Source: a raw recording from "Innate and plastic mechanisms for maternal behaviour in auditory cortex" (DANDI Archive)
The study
The authors image calcium in excitatory or inhibitory neurons of the auditory cortex of female mice while playing pure tones, recorded pup distress calls, or calls morphed in tempo. They ask how much of the cortex's sensitivity to pup calls is innate, and how experience with pups and oxytocin shape it.

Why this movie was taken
It is one of many recordings, from a control for repeated exposure to sounds under the microscope. Mouse NV103 (C57BL/6) is a pup-naive virgin female never co-housed with pups, imaged in vivo on three consecutive days; this is day 2, in a field labelled region 3. Pure tones were played, but their times are not stored. One grey panel shows two-photon imaging of a calcium indicator (type not recorded) in excitatory neurons; a cell brightens as calcium rises with firing. The excerpt covers raw frames 479-712 of 1450, acquired at about 3.9 per second: 228 frames, 0 to 58.11 s. Each is a running mean of 7 frames (1.8 s), which blurs fast events, with light smoothing; remaining fine flicker is photon noise. Contrast is fixed within the movie. Motion and bleaching are not corrected. Scale is not recorded; orientation may be rotated or mirrored.

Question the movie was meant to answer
Does calcium change in excitatory neurons of a pup-naive female's auditory cortex while pure tones are played, and if so, in which cells and when?

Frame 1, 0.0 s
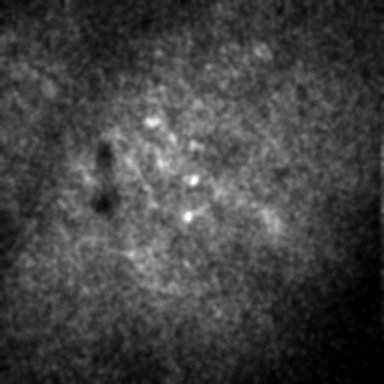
Excitatory neurons of the auditory cortex fill this field, their cell bodies set in a felt of dendrites and axons that also carries the indicator. Thalamic and cortical inputs drive these cells, local inhibition limits them, and each spike burst admits calcium through voltage-gated channels. The indicator binds that calcium and brightens within a fraction of a second, then fades over about a second or more as the cell pumps it out. In mouse auditory cortex generally, responses to pure tones are sparse and variable, and neighbours often prefer different frequencies. The recording asks which cells respond in a female without pup experience, on her second day of imaging; without tone times, no single rise can be tied to a sound.

At the start, most of the tissue gives only the diffuse glow of neuropil and weakly lit cells, while a few compact spots near the centre stand out. These could be active neurons, but also cells or cross-cut dendrites with high resting calcium or much indicator; one frame cannot separate these. Thin threads between them are probably dendrites. The paired dark gaps beside them are probably blood vessels, which lack indicator and shadow tissue below. The dim margins probably reflect weaker expression or uneven illumination, not silent cortex.

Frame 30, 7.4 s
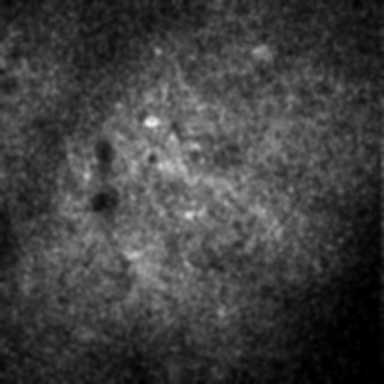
Two of the compact central structures were carrying calcium transients that have now ended, which settles part of the opening ambiguity. The lower one dims first, within about 1.3 s, and keeps a modest glow. The upper one still climbs to about 0.8 s, then falls to a low residual glow by about 3 s and stays near it. Their staggered decline suggests separate bursts of firing, or one burst outlasting the other, followed by pumps and exchangers clearing the calcium. Both are small, so they may be cross-cut dendrites rather than cell bodies.

The bright structure above them stays lit throughout, so high resting calcium or abundant indicator is more likely there than a single transient. Near 4.9 s a thin process in the tissue beyond the vessels lights briefly together with spots beside the vessels, and is gone by about 7 s. The surrounding fine anatomy keeps its pattern, so a local calcium rise in a dendrite or axon fits better than a change of depth. Most other cells show no clear transient.

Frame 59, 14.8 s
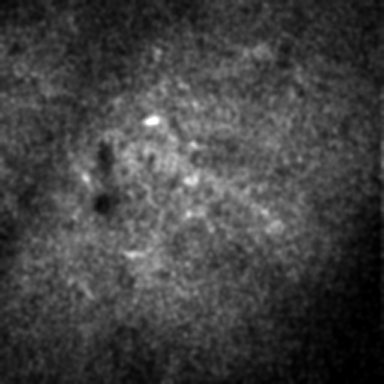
The upper of the two central structures that fell silent earlier appears to fire twice in this interval. A small rise peaks near 10.8 s and has faded by about 13 s. A second, steeper one begins near 14 s and is still growing at 14.8 s, consistent with a new burst admitting calcium faster than it can be cleared. The averaging blurs both onsets. Its lower neighbour keeps only its modest glow, so the two need not be active together.

The persistently bright structure above them holds its level until about 12 s, then climbs modestly to its strongest at 14.8 s. If this is calcium, it adds to a high baseline, so the structure may not be simply steady as I suggested earlier. The spot beside the vessels and the thin process beyond them, which lit together near 4.9 s, begin to brighten again from about 14 s. The fine anatomy around all of these keeps its pattern, which favours local calcium rises over a depth shift. Most cells still show no clear transient, and no rise can be assigned to a tone.

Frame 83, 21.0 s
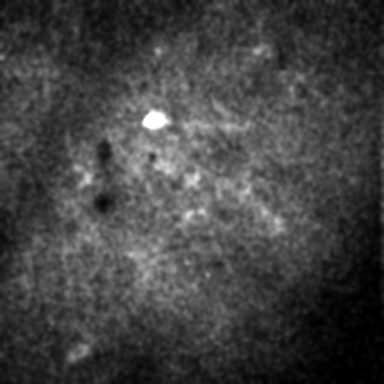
The persistently bright structure now undergoes the largest calcium rise so far. A small rise peaks near 16 s, together with one in the upper central structure, and both subside by about 18 s. The bright structure then jumps between 19.2 and 20.0 s and is larger still at 21.0 s. Repeated spiking probably admits calcium faster than pumps clear it, so my early reading of mainly static brightness looks incomplete. A thread running sideways from near it appears at the same time; it may be that neuron's dendrite, loaded by back-propagating spikes, though the connection is not resolved.

The event is not confined to one structure. Near the lower margin, a small oblong structure, possibly a cell, lights from about 20.2 s. The upper central structure begins to recover, and the diffuse neuropil rises by about 4% across the field at 20–21 s, well above its earlier fluctuations of about 1%. The fine anatomy keeps its position and pattern, so a brief, shared increase in network activity is more likely than a depth shift. Its cause, sound or internal state, cannot be told. Most neurons still show no distinct transient of their own.

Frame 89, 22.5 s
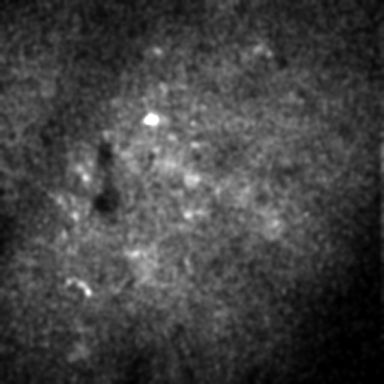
The brightest neuron or process is now losing signal, as expected if its burst has ended and pumps are clearing calcium: its saturated area holds to about 21.5 s, then shrinks by 22.5 s, though its core stays bright. The sideways thread fades with it and is almost gone by about 22.0 s, which fits a shared transient but does not prove that the two are connected. The oblong structure near the lower margin peaks near 21.5 s and then dims, and the diffuse neuropil rise is also subsiding, so the whole event was brief.

As it ends, another group becomes active. A short curved process beyond the vessels, probably a dendrite or axon, emerges from about 21.8 s and sharpens by 22.5 s, while spots beside the vessels brighten with it. It occupies the place that lit near 4.9 and 15 s, so one arbor is probably being reactivated by spiking or local input. The vessels and surrounding texture do not change in step, which makes a depth shift unlikely to explain it. The upper central structure stays moderately bright.

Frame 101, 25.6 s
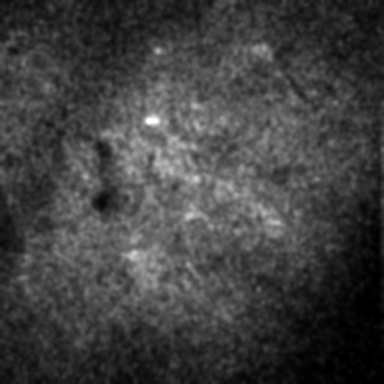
The process beyond the vessels completes a calcium transient while the earlier, larger event finishes clearing. The curved process and the spots beside the vessels stay brightest from about 22.8 to 23.3 s, then fade together by about 24.3–24.8 s, as expected if they belong to one dendrite or axon, or to several driven together. Once the averaging is allowed for, the underlying brightening lasted about a second. That duration alone would suit a brief movement too, but the surrounding vessels and fine texture keep their pattern, which supports calcium entry and clearance.

The oblong structure near the lower margin is back at its resting level by about 24.3 s. The brightest structure declines to a smaller core that remains above its earlier baseline, consistent with slow calcium clearance after heavy loading or continued low-rate firing. The upper central structure also falls from about 22.3 s. A thin dark line, probably a capillary, becomes clearer in the upper field without any broader change in the anatomy. Most neurons remain without a clear transient.

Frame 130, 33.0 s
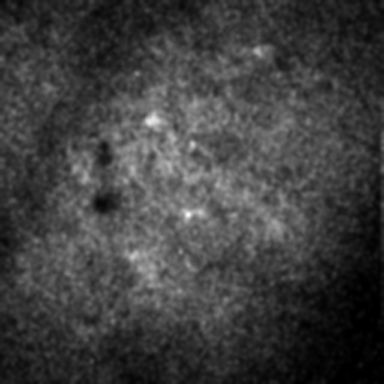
Activity appears in different places at different times. A short, branched structure near the centre, probably the lower of the original pair, brightens from about 26.4 s, peaks near 27.9 s and falls to a modest glow by about 31 s. A burst that admits calcium, followed by clearance, fits this well. An oblique thread between it and the vessels, probably a dendrite, is clear at 26.9 s but gone by about 29.2 s.

The next rises have different timing. The curved process beyond the vessels, active near 23 s, lights again and peaks near 30.2 s, gone by 31.7 s. The spot beside the vessels and the upper central structure rise at about the same time. On the opposite side, a patch with a ring-like outline, possibly a cell body with an indicator-poor nucleus, brightens at 30.5–31.7 s and fades by 33.0 s. The vessels and fine texture stay put throughout, which favours local calcium rises over movement.

The long-bright structure weakens overall, consistent with slow calcium decline. Most neurons remain without a clear transient.

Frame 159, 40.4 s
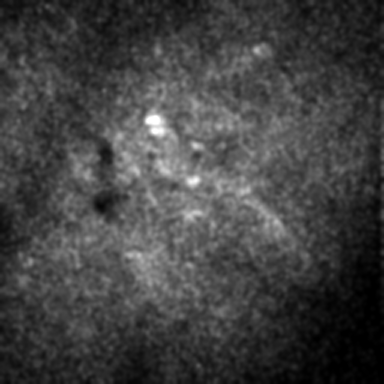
Several structures rise at different times, so the activity still looks local. The lower central structure, which had faded, brightens a second time from about 34 s, peaks near 35.6 s and is back to a modest glow by 36.4 s, consistent with a new, shorter burst. The long-bright structure rises at nearly the same time, jumping at about 35 s and peaking near 36.4 s before fading by 38–39 s; shared input could link them. Their upper neighbour behaves differently, growing slowly from about 35 s and standing out by 40.4 s, further evidence that the central structures can be active independently.

The curved process beyond the vessels lights twice more, near 36.4 and 39.4 s. With the rises near 4.9, 15, 23 and 30 s, in tissue that held still, repeated calcium entry into one arbor is the best reading, at irregular intervals of about 3–10 s.

At 40.4 s the long-bright structure brightens strongly and a compact spot lights directly beneath it, possibly another part of the same cell or an adjacent one. A long oblique band, probably a dendrite, also becomes clear over 39.2–40.4 s.

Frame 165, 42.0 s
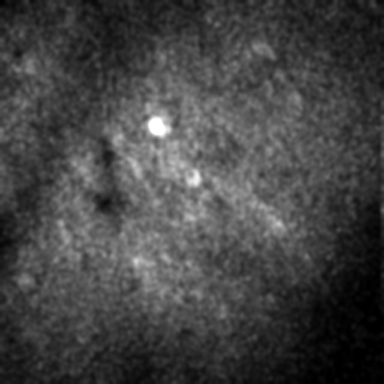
The long-bright neuron or process is probably in its strongest calcium rise since about 21 s. It and the spot beneath it fuse by 40.7 s into one saturated body, which stays large through 41.5 s and is rounder and slightly smaller by 42.0 s. This favours the spot being part of the same cell, with continued spiking loading calcium faster than pumps remove it. Saturation hides the true peak, and the rounder outline could also mean that a fuller section has entered the plane.

The tissue, which held still for the first 40 s, now makes its first clear movement. It shifts sideways, the vessel interiors pale, the small spot above the upper central structure and the lower central structure both fade, and the oblique dendrite-like band loses definition. The upper central structure becomes a hooked or ring-like outline by 41.7 s, so its change in shape is weak evidence for firing.

The diffuse neuropil brightens with the movement, by about 6–7% across the field at 41–42 s. Axons and dendrites may be more active as the animal moves or becomes aroused, or a brighter depth may have entered view; this recording cannot separate the two.

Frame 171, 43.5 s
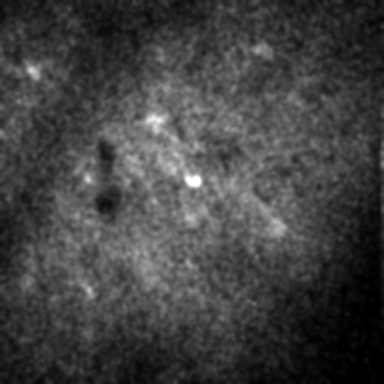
The two brightest structures now change in opposite directions, which fits one burst ending as another begins, although the tissue also returns toward its earlier depth. The long-bright neuron or process loses its saturated body steadily from 42.0 s and is only a small, irregular patch by 43.3–43.5 s. Calcium clearance could cause this, but the averaging would also stretch an abrupt exit from the plane into a fade of this length.

The upper central structure brightens meanwhile, passing from a ring through a cup shape at 42.8–43.0 s to a compact, saturated spot by 43.5 s. That favours blended positions over a nucleus as the source of its ring. A new burst is plausible, but so is better centring in the plane.

The vessel shadows darken and separate, confirming movement. A spot beside them, another near the far margin and a small process in the lower tissue also appear, so none is secure evidence of firing. Most neurons remain unchanged.

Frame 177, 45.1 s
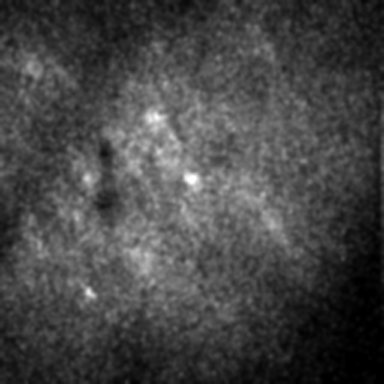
The curved process beyond the vessels probably carries another brief calcium rise here, the best candidate event of this interval. It brightens from about 43.2 to 44.0 s, while the vessels barely change and the tissue is close to the depth held for the first 40 s. It stays bright through 44.5 s, then weakens by 45.1 s. A fainter bead beside it lights along with it, as expected if both belong to one dendrite or axon loaded by spikes or local input. The same process lit repeatedly while the tissue was still, which favours recurrent activity over a brief return to the plane.

From about 44.5 s the vessels pale and narrow, so renewed movement complicates the later changes and may cut this rise short. The spot near the far margin spreads into a faint ring by 45.1 s, perhaps a cell body around its indicator-poor nucleus, and the oblique dendrite-like band loses definition. The long-bright structure recovers slightly by 44.0 s, then softens. The upper central structure stays bright but shrinks.

The diffuse neuropil starts to brighten across the field again as this movement begins.

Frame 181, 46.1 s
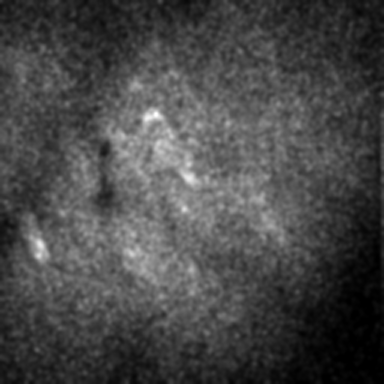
The diffuse neuropil is brightening across the whole field, to more than 10% above its opening level, as the tissue makes its largest movement so far. More calcium in the mesh of axons and dendrites is plausible: in other mice the auditory cortex depolarises when running starts (PMC5883328). A brighter depth entering view would also raise the signal everywhere, and neither running nor arousal was recorded here.

An elongated structure in the tissue beyond the vessels, near the field's edge, is the main local candidate for calcium entry. It was only a faint streak at 45.1 s and brightens at every step to 46.1 s, with a fainter tail at one end. It could be a thick dendrite or a narrow cell body loaded by a spike burst, but it appears just as the plane changes, so sectioning could produce the same ramp.

Much else changes together. The upper central structure goes from a saturated spot to a dimmer oblique streak, the long-bright structure becomes an arch, the spot beside the vessels fades, and the vessel shadows narrow. The curved process beyond the vessels is gone by about 45.6 s; movement may have ended its view early.

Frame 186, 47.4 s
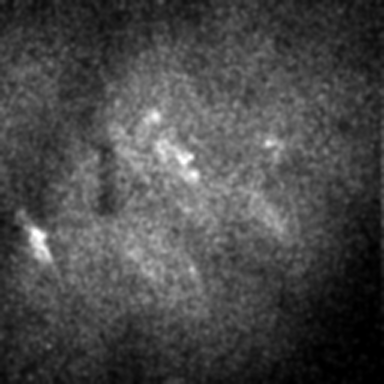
The elongated structure near the field's edge is now the best local candidate for sustained calcium entry. After pausing around 46.6 s, it brightens again to its strongest at 47.4 s, with thin tails tapering from both ends, as in a narrow cell body with two dendrites or a thick dendrite. Its climb has lasted about 2.3 s, longer than the averaging window, so a single sudden arrival in the plane no longer explains all of it. Repeated spiking could, but the tissue is now far from its opening depth, so drift could too.

The upper central structure fades by 46.6 s, then regains a bright spot at 47.1 s and a second beside it by 47.4 s. These could be a new burst lighting neighbouring structures, or blended positions of one object. A small spot across the field appears at 47.1 s. The vessel shadows blur and the oblique dendrite-like band sharpens meanwhile, so movement may contribute to both.

The neuropil stays about 12% above its opening level across the field, consistent with raised network activity or with a brighter depth. The long-bright structure shrinks.

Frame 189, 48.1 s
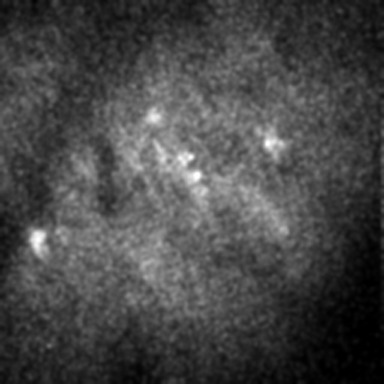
The spot across the field is now the clearest local candidate for a calcium rise: it brightens in place from 47.1 to 48.1 s and gains short, faint extensions. A small cell body or branching dendrite loaded by a spike burst would fit, but the climb is shorter than the averaging window, so arrival in the plane could produce it too.

The elongated structure near the edge passes its peak and contracts to a compact body. Thin dendrites generally clear calcium faster than thicker parts, yet its upper tail vanishes in the single step to 48.1 s. That abruptness suggests a few bright raw frames leaving the average, so brief movement probably supplied the tails, and my reading of sustained calcium entry was too confident.

The upper spot of the central pair dims while the lower stays bright and a fainter third emerges below it, perhaps beads of one dendrite. A blurred patch nearby resolves into a thin streak, also suggesting movement. The vessel interiors are at their palest, so the plane is still far from its opening depth, and the neuropil remains about 11–12% brighter across the field.

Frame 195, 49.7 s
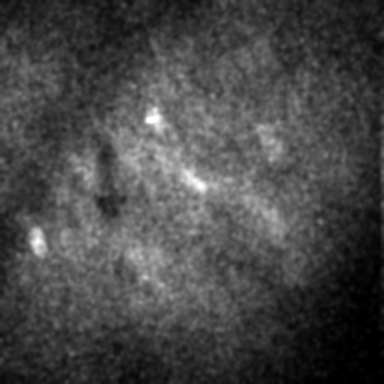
The spot across the field is ending its brief calcium rise, or leaving the plane. It stays bright through about 48.6 s, then dims to a faint, irregular patch by 49.7 s. Because that patch remains in place, calcium clearance after a short burst is plausible, but a brief visit to the plane would give much the same rise and fall.

The central group looks reshaped by movement. Its lower spots draw into one oblique rod by 49.2 s, probably the central structure joined to a neighbour beside it, while the upper spot, still distinct at 48.9 s, disappears in one step. That abruptness suggests displaced raw frames leaving the average, so my "beads of one dendrite" may have been partly one object blended at several positions.

The long-bright structure, directly above the group, brightens again from about 49.4 s. A further burst on its high baseline would fit, but the vessels darken and sharpen meanwhile as the tissue moves back, so refocusing could contribute. The edge structure narrows to an oval without its tails. The neuropil stays about 12% above its opening level across the field.

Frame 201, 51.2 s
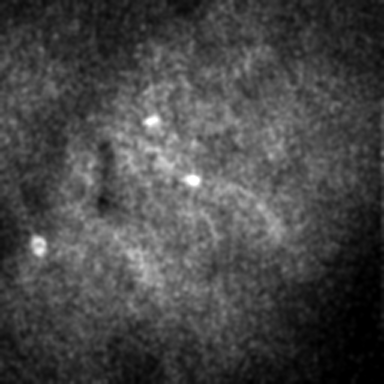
The tissue is moving back toward its opening depth, so anatomy explains much of this interval. The central rod contracts into a compact, saturated spot by 50.7 s and holds that form, as its neighbour drops out. An arching dendrite-like process and a thin curved one below the central spot become clearer together, as expected when displaced raw frames leave the average. The central structure could also carry a calcium rise, but better centring would brighten it too.

The long-bright structure peaks near 50.2 s and then starts to fade. Its rise and fall over about 2 s resemble its earlier transients, so a burst followed by clearance is plausible, though movement overlaps.

The oval structure near the edge shortens into a ring with a dim centre by 50.7–51.2 s, possibly a small cell body around its indicator-poor nucleus, although blended positions produced a false ring earlier. Its previous length was therefore probably partly motion, not a narrow cell body with two dendrites. The spot across the field has faded almost into neuropil.

The diffuse neuropil remains 10–12% brighter than at the start, only beginning to fall.

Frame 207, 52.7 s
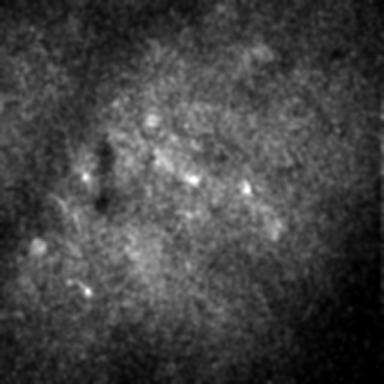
The field-wide neuropil rise is now subsiding, from about 10% at 51–52 s to below 5% by the end, as the tissue returns toward the depth it held at the start. The shared time course suggests one cause, either a bout of movement or arousal that raised activity and shifted the brain, or the changed depth alone.

Between 52.2 and 52.7 s the curved process beyond the vessels and the spot beside them light together again, joined by a thin thread between its beads, which supports a single dendrite or axon. This pair lit repeatedly in still tissue, so recurrent activity remains plausible, although returning focus could add to it. A spot beyond the central structure also appears, and curved threads, probably dendrites, show near the edge cell.

The edge ring and the long-bright structure fade from about 51.5 s and become dim discs. Calcium clearance could contribute, but the ring's centre fills as its rim fades, as expected if the plane slides off a nucleus. The central structure dims only modestly.

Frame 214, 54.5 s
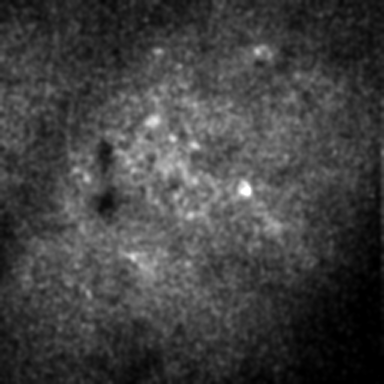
The tissue is now closest to the depth it held for the first 40 s, so anatomy seen at the start returns. Small round dark gaps, probably unlabelled cells, indicator-poor nuclei or cross-cut capillaries, two small spots and a wedge-shaped process all sharpen where they were before. The central structure sinks to its low glow by about 53.8 s and the edge cell's disc goes with it.

Against this steadier background, the curved process beyond the vessels and the spot beside them peak near 53.5 s and fade together by about 54.5 s. The plane keeps approaching its opening depth while they fade, and they behaved the same way in still tissue, so a calcium transient in one arbor fits better than a brief displacement.

The spot beyond the central structure outlasts them, becoming broader and brighter by 54.5 s. Calcium entry during a burst is plausible there. It was weak or absent at this depth earlier, which favours activity, though an imperfect return of the plane could also explain it. The diffuse neuropil is nearly back to its opening level.

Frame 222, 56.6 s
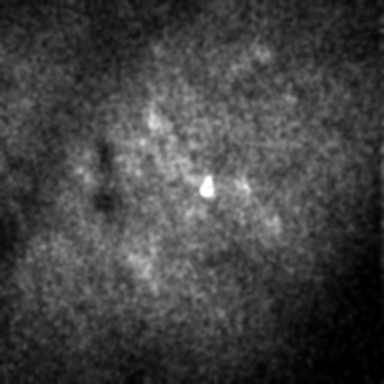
A second structure beside the central one, not the central structure itself, may now be firing. Two adjacent lobes appear by 55.6 s and fuse into a saturated wedge by 56.6 s, where one end of the oblique rod lay near 49.7 s, while the original central spot stays dim in its own place. The averaging would stretch one sudden event into such a ramp, so either a spike burst admitting calcium or an abrupt entry into the plane could produce it. The tissue leaves its opening depth again from about 55 s with little sideways motion, and the round dark gaps soften, so movement in depth is a serious alternative.

The spot beyond it stays bright through 55.8 s, then collapses to a faint streak by 56.6 s. It outlasted one averaging window, so calcium clearance after firing is plausible. However, the vessel shadows pale and narrow during its decline and the long-bright structure blurs, so loss from the plane is also likely. The neuropil rises slightly, by about 3% overall and more on the side away from the vessels.

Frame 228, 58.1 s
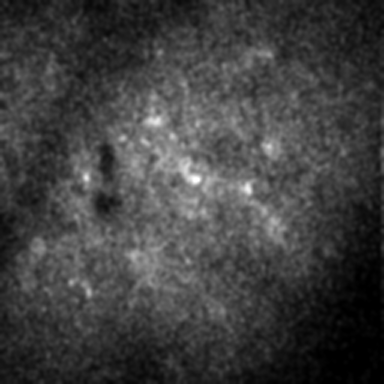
The structure beside the central one loses its signal as the original central structure recovers, so two neighbours, not one object, account for the exchange. The first holds its saturated body through 57.1 s, then fades and is nearly lost by 57.9 s. A short burst followed by clearance would fit; so would a brief exposure by the depth change near 56.6 s. The central structure brightens in its own place over the same second.

The tissue drifts partly back toward its opening depth and slightly sideways. At the very end the spot beside the vessels and the curved process beyond them start to brighten together once more, as they did repeatedly while the tissue was still. The spot across the field and the edge cell also reappear faintly, so some of this is returning anatomy. The diffuse neuropil is back near its opening level.

Over the excerpt, a few central structures and the arbor beyond the vessels carry probable calcium transients, clearest in the first 40 s. Most neurons show none of their own, and without tone times none can be called a tone response.

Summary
Excitatory neurons integrate thalamic and cortical input under local inhibition. Their spikes admit calcium, which the indicator reports until pumps clear it. For the first 40 s the tissue held still, and a few small structures changed against a diffuse neuropil glow. The upper central structure faded by about 3 s and rose again near 10.8, 16, 22 and 30 s. The lower one dimmed by 1.3 s and had two later rises, peaking at 27.9 and 35.6 s. The long-bright structure, a neuron or process, rose near 16 s, most strongly at 20–22 s, and again at 35–37 s. A curved process beyond the vessels and a spot beside them brightened near 4.9, 15, 23, 30, 36 and 39 s, probably one arbor. At 20–21 s the neuropil rose by about 4% across the field as the long-bright structure and an oblong structure lit.

From about 40.5 s the tissue moved, most at 46–49 s, and returned close to its opening depth by 53–54 s. The neuropil brightened with this movement, by 6–7% at 41–42 s and 11–13% at 46–50 s. Long-bright rises at 40.4–42 and near 50 s, an edge cell at 45–52 s and a structure beside the centre at 55.6–57 s overlap it and are harder to read. The curved process lit again near 44 and 53.5 s, close to the opening depth.

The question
The movie answers this partly. Calcium probably changes in the long-bright structure, the two central structures and the arbor beyond the vessels. The rises before 40 s are the best evidence, because the vessels and fine texture did not change with them, although a very small depth change affecting only thin processes cannot be excluded. Later local changes are weaker. Two kinds of shared rise also occurred: a small one at 20–21 s in still tissue, probably real activity, and a larger one during movement, which may be activity or a brighter depth. Most neurons show no clear transient of their own, though weak or brief responses could be missed. Some candidates may be dendrites or axons rather than cells. Without tone times, nothing links these changes to sound, and one naive female cannot show an effect of experience.

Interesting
1. The long-bright structure stays visible nearly throughout and rises repeatedly. It could be a bursting neuron, a dendrite, or an overfilled or unhealthy cell. I am moderately sure of its high baseline and of the bursts before 40 s. A structural second marker, faster imaging and a volume stack would separate these.

2. The curved process beyond the vessels and the spot beside them rise together at irregular intervals of about 3–10 s. They could be one dendrite or axon that fires repeatedly, or several driven by shared input, perhaps by some of the tones. I am fairly sure that they rise together and moderately sure that it is calcium. Tracing the arbor and logging tone times would test this.

3. The neuropil brightened across the field while the brain moved. In other work cortical neuropil signals pool many axons and dendrites (PMC5519560), and auditory cortex depolarises as running starts (PMC5883328), but depth shifts of several microns also change fluorescence (PMC7318612). A smaller shift in this mouse's day 1 recording also came with a diffuse rise. I am sure of the coincidence, not of its cause. Recording running and pupil size with a calcium-insensitive second marker would separate activity from depth.

